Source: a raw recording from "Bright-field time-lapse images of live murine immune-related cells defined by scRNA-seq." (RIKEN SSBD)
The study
Single live mouse cells were filmed in bright field, then isolated by an automated cell picker and profiled by single-cell RNA sequencing, which gave each cell its type. One set covers three cell lines (T cell, leukemia, hematopoietic progenitor); the other covers primary blood CD4+ T, CD8+ T and B cells.

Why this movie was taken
It is one of many recordings pairing a live cell's images with its sequencing-defined type; it was not chosen for any event. It shows one cell typed as T cell line, apparently imaged in a mixture of the three lines (inferred from the file name). No treatment or control is recorded; medium, temperature and substrate are unknown. Greyscale transmitted light, 20x objective, one focal plane; there is no reporter, and brightness depends on optical contrast and focus. 30 frames, 1 min apart, 0 to 29 min, none dropped or averaged. The field is 32 x 32 µm, enlarged 4x from 100 x 100 px (0.08 µm per pixel as shown), with fixed contrast. The crop appears re-centred on the cell in each frame, so travel cannot be read.

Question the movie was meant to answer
What do the shape, outline and internal bright-field texture of this cell look like over 29 min, and do they change?

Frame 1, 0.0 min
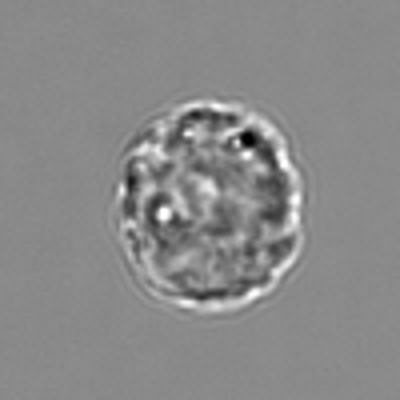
This cell is a single mouse lymphocyte from a T cell line, alive and interphase-like or at least not visibly dividing. It is about 15 by 16 µm across, much larger than the 6 to 8 µm typical of resting blood T cells and in keeping with a growing, cycling lymphoblast. In such cells a large nucleus usually fills most of the volume, leaving a thin cytoplasm with mitochondria, endosomes, lysosomes and lipid droplets. Beneath the membrane, an actomyosin cortex sets the shape: even tension keeps the cell round, while local actin assembly or cortical weakening pushes out ruffles or blebs. The recording asks how much this form and texture change in half an hour, in a cell later identified by its RNA.

At the start the cell is rounded and unpolarized, with no leading edge or trailing uropod, so it is probably weakly attached. Its continuous outline, shallowly scalloped along one flank, suggests an intact membrane with mild cortical unevenness. Two compact refractile bodies stand out, a dark one close to the margin and a bright one about halfway between centre and margin; they are probably droplets or vesicles, and their opposite contrast may only reflect different heights relative to focus. The mottled centre likely includes the nucleus, but no nuclear border can be traced.

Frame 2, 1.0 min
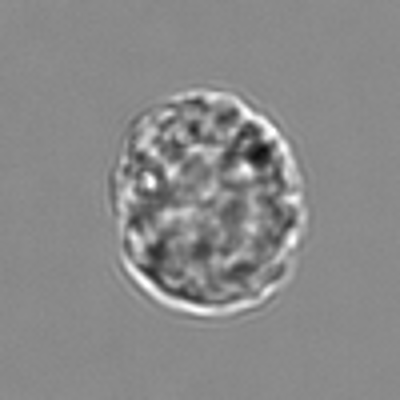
The cell probably turned slightly as a whole while its cortex pushed one end outward. Three landmarks, the dark body, the bright body and the small swelling on the lower flank, all shift in the same sense around the cell centre, the dark body and the swelling by roughly 15 to 20 degrees and the bright body by about 30. If these are the same structures, a loosely attached cell turning or rolling explains the shared part more simply than separate motor transport. The bright body also lies about 1 µm farther from the centre, so organelle movement or tilt must add to the turn.

The cell is about 1 µm longer, with a broad, shallow bulge at the upper end bounded by a notch beside the dark body. Local actin assembly or a relaxed patch of cortex could produce this, though a tilted cell would also show a different profile. Granules now stand out inside the bulge, suggesting it contains organelle-bearing cytoplasm rather than being a clear, newly formed bleb; a focus change may contribute. No stable polarity is evident yet.

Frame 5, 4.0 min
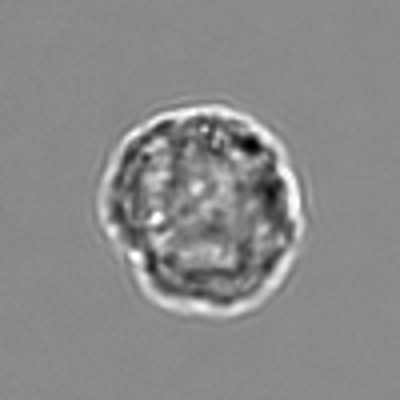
The cortex keeps remodelling the cell's shape without giving it a lasting direction. The bulge at the upper end is absorbed within about a minute. A small pointed protrusion then forms at the opposite end and flattens, and the cell passes through a broader, angular form before rounding up. It goes from about 15 by 18 µm to 16 by 17 µm and now has a new shallow notch on its left flank. Short-lived deformations at changing sites fit fluctuating actomyosin tension and actin assembly, probably with weak adhesion; rolling could also move some of them in and out of profile.

The dark body stays near the margin, while the bright one looks elongated or double at 3 min and compact again by 4 min, perhaps two neighbouring vesicles. Their unequal shifts weaken a purely rigid turn and suggest some independent organelle movement. Granules gather around a smoother interior, probably the nucleus, but the curved line inside the lower margin could be its edge, a cytoplasmic fold or a focus effect.

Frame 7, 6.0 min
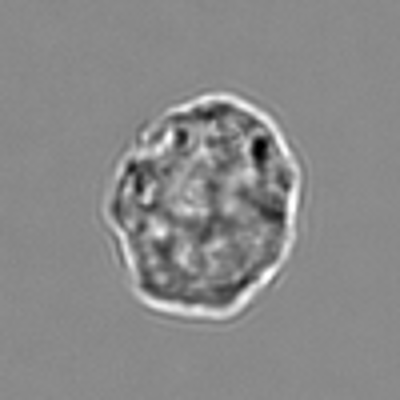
The cortex reshapes the cell again, drawing it from nearly round to about 15 by 18 µm within two minutes. The upper end becomes pointed by 5 min, with a straightened flank beside it, then broadens into a blunt cap by 6 min. A deeper cleft has now opened on that flank, where the bright margin steps inward past a faint outer rim. This probably reflects local contraction beside a weaker or actively protruding patch, though a fold or ruffle partly out of focus would look similar. The intact outline and short-lived shapes still argue against stable polarity.

The dark body, the bright body and the older left-flank notch all shift in the same sense over the two minutes, by roughly 7, 24 and 20 degrees, and the interior texture as a whole matches best after a turn of about 10 degrees a minute. A slight whole-cell turn therefore probably contributes alongside cortical deformation, with some independent organelle movement. The curved line inside the lower margin fades as the interior becomes mottled, which weakens its reading as a fixed nuclear edge; tilt or refocusing could hide it.

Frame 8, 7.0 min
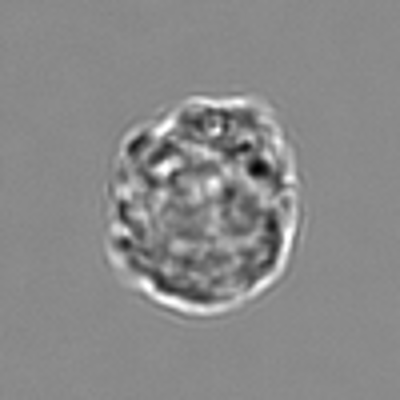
The cortex swaps one local deformation for another with little change in overall size, still about 15 by 18 µm. The upper end flattens into a broad, shallowly dented cap, and a rounded lobe containing dark granules fills out beside the cleft on the upper left flank. Granules in the lobe suggest that organelle-bearing cytoplasm has moved into it, rather than a clear bleb forming there. A small indentation appears on the opposite flank, where the rim looks thin and doubled, as a membrane fold or ruffle would. Actomyosin contraction beside weaker or protruding patches probably drives these changes.

The dark body rounds up and sits about 1.5 µm further along the flank. The bright body, if the same one, shifts in the same rotational sense but farther and inward, so a turn or tilt probably combines with independent organelle movement. Granules again frame a smoother central area, possibly the nucleus, but no border is traceable.

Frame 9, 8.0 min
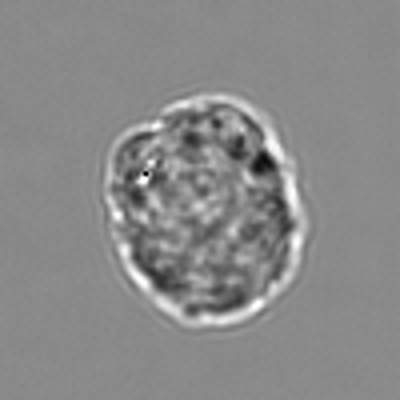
The cell evens out much of its cortex within a minute, but its upper-left lobe persists. The dent in the cap becomes a smooth dome, the uneven left flank and the small indentation opposite it are mostly gone, and the lobe fills out behind a continuous rim. The gap between lobe and cap narrows into a sharp notch within about 1.5 µm of its earlier place; a membrane fold or locally raised cortical tension could do this, and nothing here separates them. Its outline enlarges by nearly a tenth in area, mainly by lengthening to about 18.5 µm, too fast for growth; slight flattening, tilt or refocusing is likelier.

The bright body, if the same one, lies about 1.5 µm farther outward in the base of the lobe, while the dark body moves only about 0.5 µm and now abuts the margin. With the cleft nearly fixed, a simple in-plane turn explains little here; cytoplasmic flow, vesicle movement or tilt fits better. The bright body's black centre may be an intensity-scaling artefact. The smoother central area becomes mottled, so it still cannot be identified as the nucleus.

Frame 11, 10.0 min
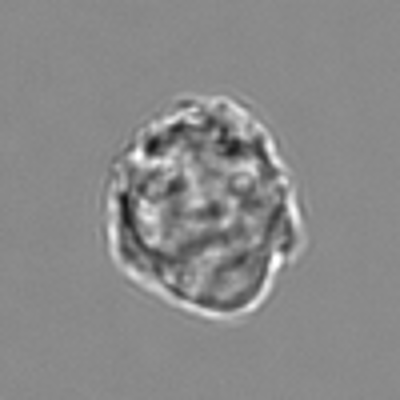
The cell takes its upper-left lobe back within a minute, then moves its main deformation to the lower end. By 9 min the lobe has flattened and its cleft is almost gone, leaving a faint-rimmed flap. A step opens on the lower right flank and by 10 min deepens into a notch, beside which the lower end narrows into a smooth, rounded lobe. The upper margin meanwhile becomes ragged and doubled, as small membrane ruffles or folds would look. Local actomyosin contraction with actin-driven ruffling elsewhere probably explains this; the cell stays near 16 by 18 µm.

The interior changes mostly after 9 min. The bright body and the marginal dark body can no longer be followed, while dark granules cluster under the ragged end and a faint ring-like body about 2 µm wide appears beneath the upper right flank. A dark curved line now runs inside the left flank toward the lower lobe: perhaps the nuclear edge, perhaps a deep fold. Such an abrupt change suggests tilt or refocusing as well as organelle movement.

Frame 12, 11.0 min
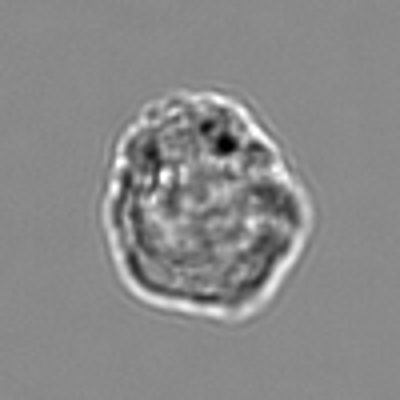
The cell reabsorbs its lower lobe within a minute and spreads the deformation around a broader, angular outline. The lower right notch opens into a shallow concavity below a new blunt corner on the right flank, while the lower left flank fills out. Local contraction there has probably relaxed, letting cytoplasm redistribute, although tilt could also change the profile. The upper left margin stays beaded, as persistent small ruffles or folds would look, while the rest of the rim is smoother.

Two dark granule groups stay within about 1 µm of their earlier positions under the upper end. One is now a compact, black body about 1.5 µm wide with a smaller neighbour, probably a droplet or vesicle coming into focus rather than forming anew. The dark line inside the left flank now follows the lower margin, which favours a fold or cortical edge over a fixed nuclear border. A finely mottled central region lies below the granules; it may be the nucleus, displaced to one side of organelle-rich cytoplasm.

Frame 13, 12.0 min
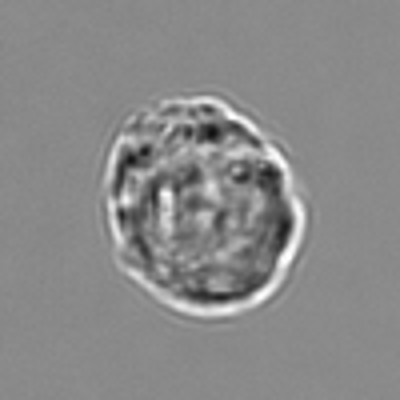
The cell relaxes its angular form into a rounder one within a minute, while small surface irregularities persist. The lower end becomes a smooth arc and the blunt right corner shrinks to a shallow bulge beneath a new notch, leaving the cell about 16 by 18 µm. Cortical tension has probably evened out there. The upper left rim is now faint and broken by overlapping edges, which favours persistent ruffles or folds, partly out of focus, over a broad bleb.

The black body and its smaller neighbour, if the same pair, shift about 1.5 µm in the same rotational sense as the left granules, suggesting a turn of roughly 10 to 15 degrees. The black body also appears fainter and farther outward, so tilt or cytoplasmic movement probably contributes. A ring-like vesicle about 1.5 µm wide shows again deeper to the right, within about 1 µm of the ring seen at 10 min. Because the black body is visible beside it, the ring is probably a separate vesicle drifting in and out of focus. Granules again border a mottled centre, still only possibly the nucleus.

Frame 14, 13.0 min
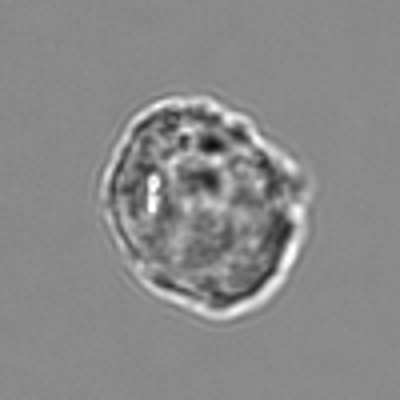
The cell smooths its upper left cortex within a minute while a new deformation forms on the right flank. The broken, overlapping rim becomes a continuous arc, so those ruffles or folds lasted only a few minutes or moved out of the focal plane. Above the right notch, a small faint-rimmed flap juts out by about 1 µm. It could be an actin-driven ruffle or a small bleb; its grey, textured interior does not settle which. The lower end becomes bluntly angled, but overall size hardly changes.

The bright streak inside the left flank sharpens into a two-lobed rod about 3 µm long, shifted about 1.5 µm outward and up. It is probably a pair of vesicles or an elongated organelle coming into focus. The black body and its smaller neighbour instead move almost 1 µm inward, so a simple in-plane turn does not fit; tilt, refocusing or cytoplasmic flow does. A faint ring persists apart from the black body, favouring a separate vesicle.

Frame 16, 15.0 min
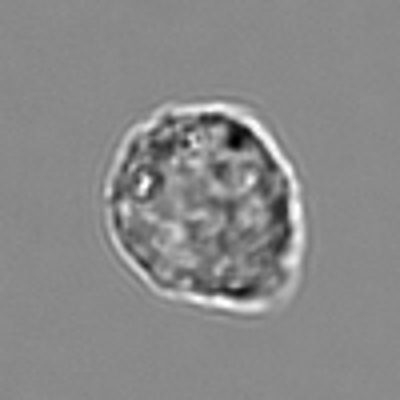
The cell takes back its right-flank flap within a minute while drawing out to about 14.5 by 18.5 µm along a diagonal, with only a shallow notch marking the flap site at 14 min. By 15 min it has shortened by about 1 µm and moved its main deformation to the lower right: the right and lower margins have straightened, meeting at a blunt corner with a faint, widened rim, while a small step forms at the upper left. Changing actomyosin tension with a weaker or actin-driven patch at the corner probably explains this; a low ruffle or a small bleb would both fit, and no lasting polarity appears.

The black body moves about 2 µm toward the upper right margin, and its gap from its smaller neighbour, if the same pair, widens from about 2 to at least 3.5 µm. That favours independent organelle movement or cytoplasmic flow over a rigid turn. The neighbour is a dark core in a bright ring at 14 min and only speckles by 15, probably a focus change. The ring beneath the black body stays nearly in place, supporting a separate vesicle. The two-lobed rod shortens to a compact bright body with a dark halo, probably vesicles tilting or leaving focus rather than fusing. No nuclear border emerges.

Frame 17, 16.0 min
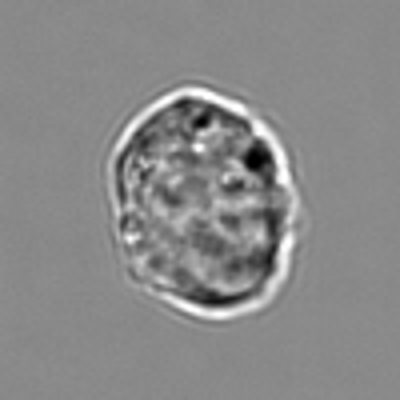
The cell keeps nearly the same proportions, about 15 by 18 µm, but its long axis swings from diagonal to nearly upright. The black body moves about 2.5 µm along the right margin, roughly 25 to 30 degrees about the cell centre, and the blunt lower right corner gives way to a rounded lower end in the same rotational sense. The dark granule now under the upper end is probably the black body's smaller neighbour, shifted about 15 degrees the same way, and a speckled patch at the upper left lies where a turn of about 10 degrees would carry the bright body. A turn of a loosely attached cell probably explains the shared part. The unequal shifts, and the bright body's change to speckles, mean that tilt, refocusing or cytoplasmic flow must contribute; a new bright spot nearer the lower left margin is probably another vesicle.

The cortex also deforms locally. The upper end forms a blunt point, and the right flank develops a thin-rimmed bulge about 4 µm long, with a faint fringe beyond it. This could be a weak patch of cortex bulging outward or an actin-driven ruffle partly out of focus.

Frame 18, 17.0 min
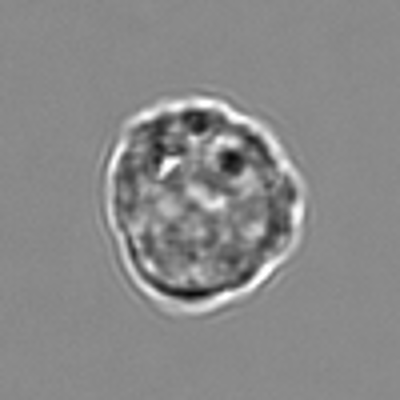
The cell pulls in its pointed upper end and rounds up to about 16 by 17 µm, while the right-flank bulge broadens instead of being taken back. The bulge is now a blunt corner about 6 to 7 µm long, with a continuous rim and dark, textured cytoplasm behind it; the faint fringe is gone. This favours a weaker patch of cortex that has filled with cytoplasm over a thin ruffle, although tilt could also bring a wider profile into view. The lower left flank fills out and the lower right straightens, so cortical tension has probably redistributed again.

The black body moves about 2 µm inward from the margin and looks softer, while the dark granule under the upper end shifts less than 0.5 µm. A whole-cell turn in the plane therefore cannot explain this step; vesicle movement, cytoplasmic flow or tilt must. A bright wedge appears at the upper left, probably vesicles coming into focus. The larger granules lie above a finely mottled lower region, possibly the nucleus, still without a traceable border.

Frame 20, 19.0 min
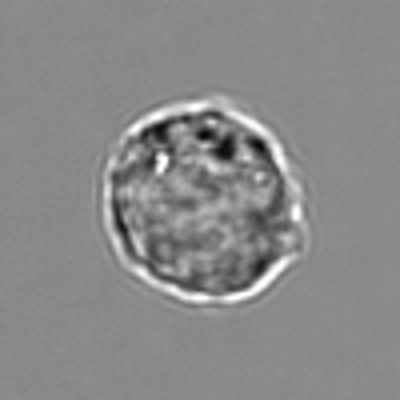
The cell briefly elongates and then rounds up, while its right-flank bulge shrinks into a smaller lobe. At 18 min it is egg-shaped, about 16 by 18 µm, with the right flank smooth and broad and a cleft in the upper left flank. By 19 min the cleft has mostly closed and the body is nearly round, about 16 µm across. Cortical tension has probably evened out over most of the surface, leaving a thin-rimmed lobe about 4 to 5 µm long at the lower right, ending at a sharp step. Its grey, textured interior fits either a ruffle or a small bleb.

The black body moves less than 1 µm, but the upper dark granule approaches it, roughly halving their 4 µm gap, mostly in the last minute. Independent organelle movement or tilt explains this better than an in-plane turn. Granules now cap the upper third above a broad, finely mottled region, which strengthens the reading of an off-centre nucleus, though no border shows.

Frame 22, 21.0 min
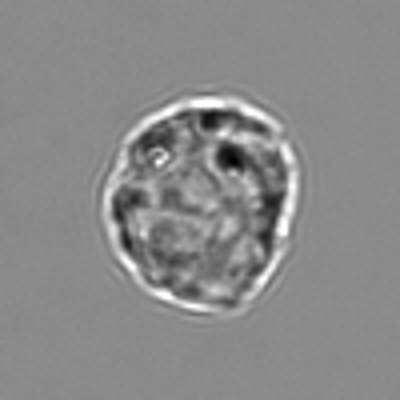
The cell takes back its lower right lobe by 20 min and raises a thin-rimmed flap on the lower left, which is gone a minute later. Short-lived ruffles or small blebs on opposite flanks fit a cortex whose weak or actin-driven patches keep changing place, without settling into a front and rear. The cell then lengthens from nearly round to about 15 by 17.5 µm: the right flank straightens, a notch breaks the upper right rim, and the lower end narrows to a blunt corner. Local contraction probably does this, though tilt could contribute.

The black body moves less than 1 µm, while the upper dark granule separates from it again, from about 2 to 3.5 µm, so their earlier approach was no lasting association. The bright body breaks into small spots and then a ring, suggesting a vesicle cluster or refocusing. Curved lines now cross the mottled region I read as nucleus; they could be nuclear folds or overlying membrane, so that identification remains open.

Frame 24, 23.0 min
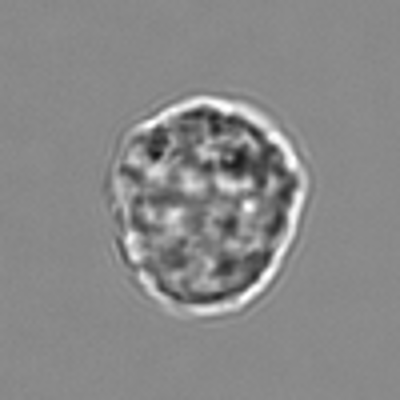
The cell pinches its right flank and then releases it within a minute. By 22 min the upper right rim has resealed its notch into a smooth dome overhanging a concave flank, with a smaller indentation opposite, giving a slight waist. By 23 min the flank has filled out, leaving a blunt corner where the dome ended. This probably reflects brief local actomyosin contraction and relaxation. A cleavage furrow is unlikely, because the waist is lopsided and vanishes rather than deepening. The left rim now splits into faint, doubled edges, as a low ruffle or fold would look; overall size stays near 15 by 17.5 µm.

The black body stays within about 1 µm but fades and breaks up, while the upper left vesicle cluster goes from bright ring to speckles to a dark patch. Fixed positions with changing contrast favour tilt or refocusing over organelle loss. The lines crossing the supposed nucleus give way to coarse mottling, so they were not a stable nuclear feature in this focal plane.

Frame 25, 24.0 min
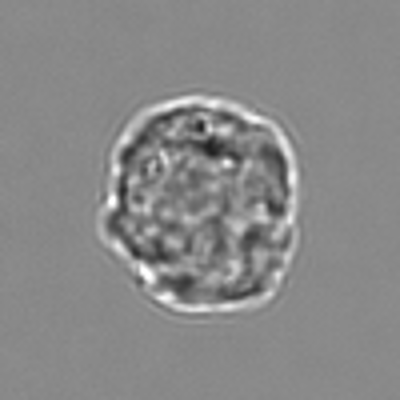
The cell pushes out a small new lobe on its lower left flank, within the stretch where the rim was faint and doubled a minute ago. The lobe is about 3.5 µm long and juts out about 1 µm, with a thin rounded rim over dark contents. It is probably a small bleb or a ruffle that has filled with cytoplasm. The flank below it straightens, the blunt right corner flattens, and a small step appears lower on the right, while overall size hardly changes. Cortical tension has probably redistributed once more, without a lasting front.

The black body, if the same one, shifts about 2 µm, nearly 30 degrees about the centre, while the upper left vesicle cluster and the upper dark granule shift only about 5 to 10 degrees in the same sense. A whole-cell turn can therefore account for at most about 10 degrees, and the black body's extra travel points to independent organelle movement, flow or tilt. The cluster is ring-like again, supporting tilt or refocusing over organelle loss. Fine mottling returns below the upper granules, so the off-centre nucleus remains plausible, but no continuous border shows.

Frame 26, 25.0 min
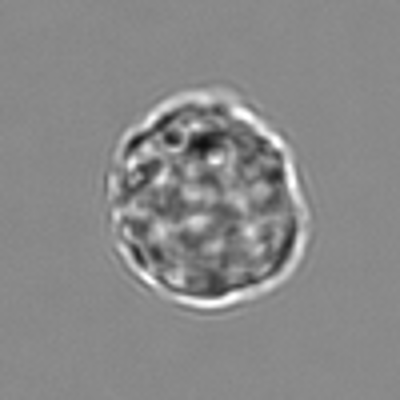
The cell takes back its small lower left lobe within a minute and becomes pear-shaped, still about 16 by 17.5 µm. The upper end narrows to a blunt cap with a shallow dent on each side, the upper right flank straightens, and the lower right fills into a broad shoulder where there was a small step. Cytoplasm has probably redistributed from the tighter upper cortex toward a relaxed patch, though tilt could add to this. The lobe's quick loss fits a brief bleb or ruffle. Faint doubled edges remain along the left rim.

The upper dark granule, the black body with its bright neighbour, and the left vesicle cluster all shift in one rotational sense, by roughly 10 to 25 degrees, so a slight turn is likely. The granule moves farthest, about 2.5 µm, and gains a bright ring, so vesicle movement or refocusing also contributes. Coarse blotches replace the fine mottling below them; these could be chromatin or defocused vesicles, and no nuclear border shows.

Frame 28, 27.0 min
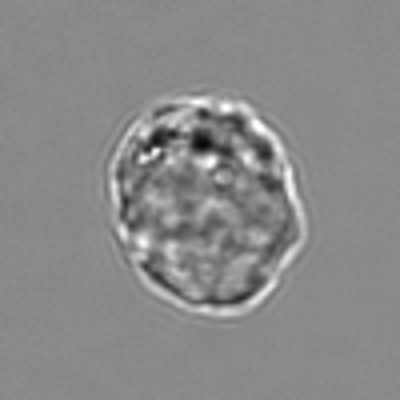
The cell smooths its pear shape within a minute and moves its main deformation to the right flank. By 26 min the dents beside the cap are gone, leaving a broad dome, and a notch undercuts the flank above a small jutting lobe. By 27 min the notch has filled and the lobe has become a blunt, thin-rimmed corner above a new concavity. Brief local contraction followed by cytoplasm refilling a relaxed patch would explain this, though tilt could contribute. The doubled left rim is now mostly a single edge, but at 27 min the upper left rim turns faint and splits, as a low ruffle or fold there would look. Overall size stays near 16 by 17.5 µm.

The black body and its bright neighbour stay within about 1 µm, while the left vesicle cluster and the upper dark granule move toward each other, by about 2 and 1.5 µm, cutting their gap from about 4 to 1.5 µm in the last minute. This favours independent organelle movement or tilt over a turn, and the interior texture shows none. A faint ring-like vesicle appears beside the black body, probably coming into focus. Granules again cap a more evenly mottled region, consistent with an off-centre nucleus; a continuous border is still missing.

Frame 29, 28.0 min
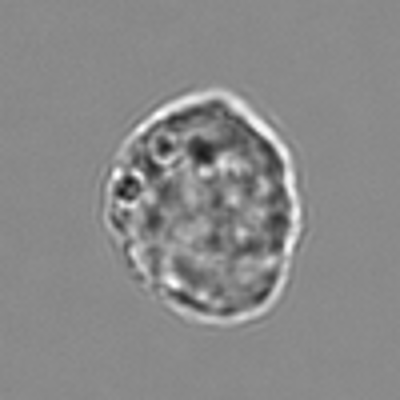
The cell tightens its upper cortex into a blunt point within a minute, with nearly straight flanks on either side, and lengthens slightly to about 15.5 by 18.5 µm. The right corner and the concavity below it shrink to a small kink, so that deformation was brief too. Actomyosin contraction, with cytoplasm redistributed along the cell, probably explains this, though tilt could add to it. The lower left rim splits again into a bright inner edge and a faint, beaded outer one, as a recurring low ruffle or fold would look.

The black body, with its bright neighbour below, moves less than 1 µm and softens slightly. The upper dark granule also moves less than 1 µm but now has a complete bright ring, and a second dark-centred, bright-ringed body lies against the left margin, about 3.5 µm from where the vesicle cluster was. Each is about 2 to 2.5 µm across. The second may be the cluster carried outward or a different vesicle; coming into sharper focus is likelier for both rings than new formation. The faint ring beside the black body is lost; tilt or refocusing fits. The nuclear border remains unseen.

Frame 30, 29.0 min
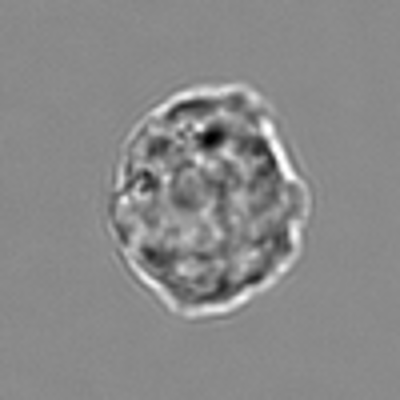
The cell pulls in its pointed upper end within a minute and raises a small lobe on the right flank, near the kink seen at 28 min. The lobe is about 3.5 µm long and juts out about 1 µm. Its thin rim bridges a gap between two thick, bright stretches of margin, which favours a bleb over a weakened patch of cortex, though a ruffle is possible. The upper end becomes a broad, stepped cap and the lower left flank straightens, while overall size stays near 16 by 18.5 µm.

The black body moves about 1 µm and darkens, and both ringed bodies on the left lose their complete rings; the upper one is now a dark patch in nearly the same place, and the lower lies about 2 µm farther in. Those rings were therefore at least partly focus-dependent, so their measured width is uncertain. A faint round outline about 3 µm wide appears centrally: perhaps a nucleolus, vesicle or fold.

Over 29 minutes this cell kept remodelling its cortex, with an intact outline but no lasting polarity or visible division.

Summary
This cell is a large, rounded T-line lymphocyte whose shape probably reflects a balance between cortical actomyosin tension, cytoplasmic pressure and local actin assembly. Over 29 min it never settled: lobes, notches and flaps formed and mostly vanished within one to four minutes at changing sites, and events shorter than the 1 min interval would be missed. Examples are the upper-left lobe (7 to 8 min, gone by 9), the lower lobe (10, gone by 11), the right-flank bulge (16 to 17, reduced to a small lobe by 19 and gone by 20), a brief waist (22) and a new right-flank lobe (29). Between them the cell rounded up, as at 4 and 19 min. No front or rear persisted, and it did not divide. Small turns probably occurred (best supported at 5 to 6, 12 and 25 min, possibly also 1 and 16) but went both ways, and organelles often moved unequally, so vesicle movement, cytoplasmic flow or tilt also contributed. Without labels, the molecular causes remain inferred, and tilt or refocusing could mimic some changes.

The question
The movie answers partly. Shape and outline are clear: the cell stays roundish to oval, about 15 to 16 by 16 to 18.5 µm, inside a bright, mostly continuous margin that changes nearly every minute. Frames 0, 8, 15, 23 and 29 min show a round form, a lobed one, a blunt corner, an angular oval and a stepped outline with a small lobe. Texture is described less securely. It is mottled throughout, with dark or bright bodies mainly in the upper half, but contrast shifts with focus, so organelle changes cannot be separated from tilt. No nuclear border is traceable. Activity varies within the type: of two other T-line cells filmed the same way, a larger one changed its outline about half as much per minute and a smaller one slightly more. One cell therefore cannot show whether these features distinguish T-line cells from the other types.

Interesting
1. Cortical deformations wander without polarity. The cell may have fluctuating contractility with too little adhesion or guidance to stabilise a front. In other work, a human T cell line polarises rapidly when given the chemokine CXCL12 [PMC2808253], and partial Arp3 loss in primary T cells lowers cortical tension and brings on blebbing [PMC7028084]. I am confident about the shape changes, but not the mechanism. Faster imaging of F-actin and myosin, with myosin or Arp2/3 inhibitors, a chemokine and an adhesive substrate, would separate blebs from ruffles and test guidance and adhesion.

2. The larger granules often cap the upper half, above a more evenly mottled region (clearest at 17 to 19 and 27 min), although lobes form all around; most of the strong contrast lies in the upper half in nearly every frame. This could be an organelle-rich pole near the centrosome beside an off-centre nucleus, a hidden polarity that the small turns do not carry away. One of the two other T-line cells shows a similar bias to the same side and the other does not, so uneven illumination is not fully excluded. Confidence is moderate for the arrangement and low for identity. Live DNA, tubulin and lysosome dyes with z-stacks would test it.

3. Some compact bodies switch between dark, bright, speckled and ringed forms within a minute (14 to 15, 21 to 23 and 28 to 29 min). They may be lipid droplets or vesicles changing height; remodelling is less likely. Confidence is moderate. Neutral-lipid and endolysosomal dyes with rapid z-stacks would tell.

